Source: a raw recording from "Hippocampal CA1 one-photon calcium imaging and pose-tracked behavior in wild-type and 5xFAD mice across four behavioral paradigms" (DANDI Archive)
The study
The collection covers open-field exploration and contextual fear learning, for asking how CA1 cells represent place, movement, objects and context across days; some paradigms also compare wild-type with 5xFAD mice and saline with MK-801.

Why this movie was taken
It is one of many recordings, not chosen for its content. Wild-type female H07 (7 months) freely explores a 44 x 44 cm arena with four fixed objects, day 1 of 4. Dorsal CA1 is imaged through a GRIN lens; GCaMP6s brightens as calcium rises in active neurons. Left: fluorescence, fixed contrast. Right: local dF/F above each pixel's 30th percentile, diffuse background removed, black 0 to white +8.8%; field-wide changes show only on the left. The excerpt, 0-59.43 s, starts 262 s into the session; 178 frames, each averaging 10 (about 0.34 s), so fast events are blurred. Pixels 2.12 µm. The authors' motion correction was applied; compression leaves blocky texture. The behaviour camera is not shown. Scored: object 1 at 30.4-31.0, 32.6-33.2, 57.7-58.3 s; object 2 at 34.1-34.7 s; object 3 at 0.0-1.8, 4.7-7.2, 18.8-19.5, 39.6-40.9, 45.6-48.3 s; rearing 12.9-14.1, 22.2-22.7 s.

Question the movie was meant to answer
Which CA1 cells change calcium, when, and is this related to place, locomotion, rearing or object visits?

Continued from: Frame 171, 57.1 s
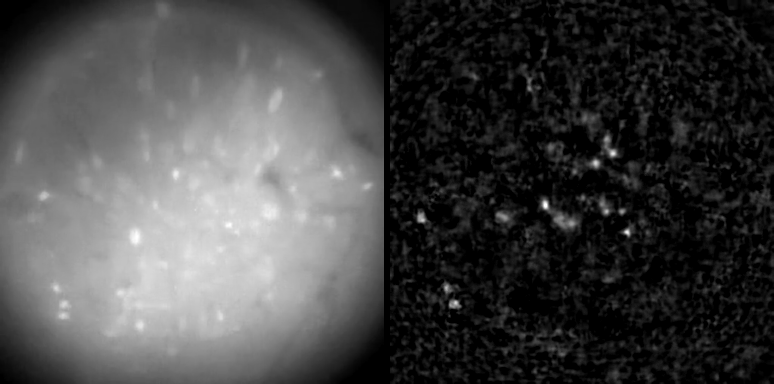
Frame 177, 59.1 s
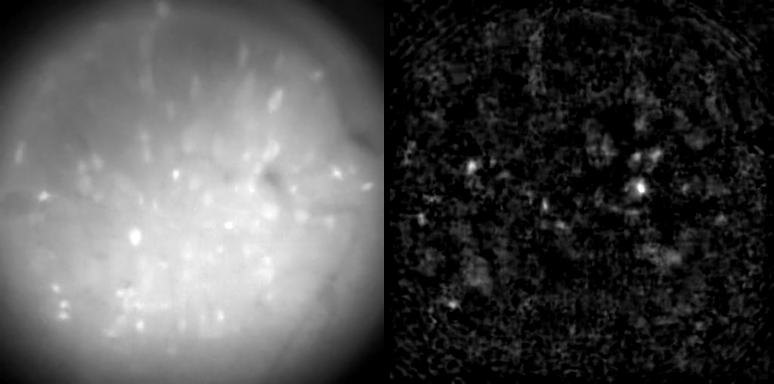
CA1 activity passes to cells around the vascular shadow as the mouse visits object 1 (scored 57.7-58.3 s), with the strongest response coming just after contact. The pair above the shadow fades by 58.4 s, and the narrow central cell dims more slowly. The profile below that cell brightens at 57.4 s and then declines, consistent with waning spiking and calcium clearance.

Two cells above the shadow become distinct at 58.1-58.4 s, while a cell on the far side builds from 58.1 s through 59.1 s. That far-side cell is the one that stayed high from about 9 s until the first rear, far from any object 1 visit, so place or running explains it better than object 1. The onsets above the shadow fit contact or place; slowing is unlikely, because recorded speed rises from about 9 to 13 cm/s. A soma beside the shadow, without a compact signal at 58.4 s, is the field's brightest at 58.8 s and stronger at 59.1 s, suggesting a burst during departure. Its delay resembles the burst after the first object 1 visit, but here one soma dominates, and it is not at the position of that burst's brightest cell.

Diffuse raw fluorescence stays high during this running while broad, faint patches emerge, perhaps neuropil or deeper cells.

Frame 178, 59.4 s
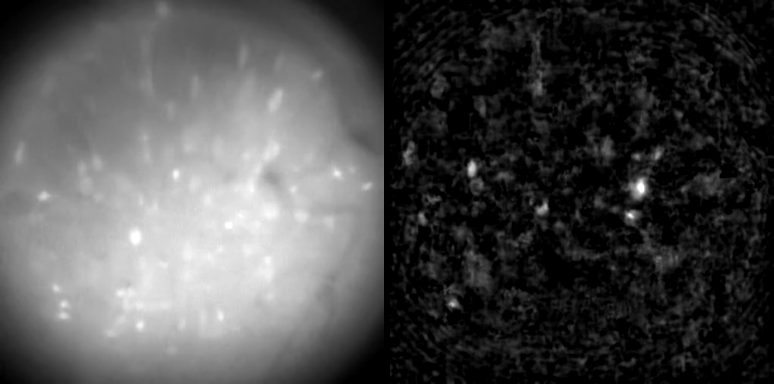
CA1 activity narrows to the region beside the vascular shadow about 1 s after the object 1 visit, as one soma keeps its calcium high and another below it joins. The leading soma stays in place and its bright area grows slightly, so it is probably still spiking or near its GCaMP6s peak. Just below it, a faint profile becomes a compact bright soma within one frame, consistent with a burst; the first cell's fixed position makes a tissue shift an unlikely cause.

The two cells above the shadow dim, as expected when firing slows and calcium is cleared, while the far-side cell that began to build at 58.1 s is still rising. The broad patches fade quickly, so they may be brief neuropil activity or background fluctuation.

This second post-contact recruitment would suit departure coding, but position, heading or the fast run (about 13 cm/s) explains it equally well. Across the excerpt, CA1 turnover runs through and between visits. A few cells return around the same object, but none responds on every visit to it, so no cell is shown to code an object reliably.

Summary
CA1 cells fire when CA3 and entorhinal input overcomes local inhibition. Bursts let in calcium, which brightens GCaMP6s; the signal then fades over a second or more. The indicator's CAG promoter is not specific to pyramidal cells, so some cells may be interneurons. Activity stayed sparse throughout, with small groups of cells replacing one another.

A soma near the vascular shadow led during the first object 3 visit and then faded (0-8 s). Two distant somata followed (from 5.4 and 6.4 s), then a compact group around the first rear (13.1-18 s). The first soma and its two neighbours returned at 16.1-18.1 s, before the 18.8 s object 3 visit. Sharp clustered bursts came after object visits, at 31.6-32.2 s (object 1, mouse moving) and 41.6-42.3 s (object 3, mouse coming to a stop), the second growing into a staggered sequence. Cells changed over within the 45.6-48.3 s visit, when one distant soma from 6.4 s fired again, for about 9 s. Somata beside the shadow became active after the last object 1 visit (58.8-59.4 s).

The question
Partly answered. The movie shows which cells change calcium and when. Recorded speed and zones narrow the reasons, but exact position and heading are not shown.

Several cells recur, none on every visit to one object. Most returns begin before contact or outlast it, so place, route or approach fits better than touching an object. The two rears did not recruit a matching dominant soma (13.8, 22.8 s), and one neighbour from the first rear became the brightest cell of the 32 s burst. Locomotion shows in the diffuse signal: it rises and falls with speed (correlation about 0.7 over 2 s averages), while summed local activity does not rise with speed.

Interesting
1. The same far-side soma fires at 6.4-12.1 and 47.7-56.4 s. Both episodes start about 2 s into the only object 3 contacts longer than 2 s and continue while the mouse is in the centre, at different speeds. It may have a place field or a direction preference on the way out from object 3. Sure of the recurrence, unsure of its meaning with two examples. Test: map its firing over the whole session against position, heading and contact time, then move object 3.

2. Two central somata fire together at 27.2-29.5 and 55.4-57.1 s, each time by a wall 1-3 s before an object 1 visit; three cells near the shadow likewise recur around object 3 (0, 16.1-18.1 s). These may be small ensembles for particular routes. In other work, CA1 place cells with similar fields are not clustered anatomically [PMC12933062], so nearness alone means little. Moderate confidence. Test: compare their joint firing across all approaches, and with shuffled spike times.

3. Diffuse fluorescence follows running speed here, more strongly in the same mouse the next day (0.85) and more weakly in another mouse (0.45). It may reflect neuropil driven during running; blood volume or focus could also explain it. Sure of the relation here, unsure of the cause. Test: add a calcium-independent control channel, and field recordings to ask whether bursts like the one at 42 s are ripples.

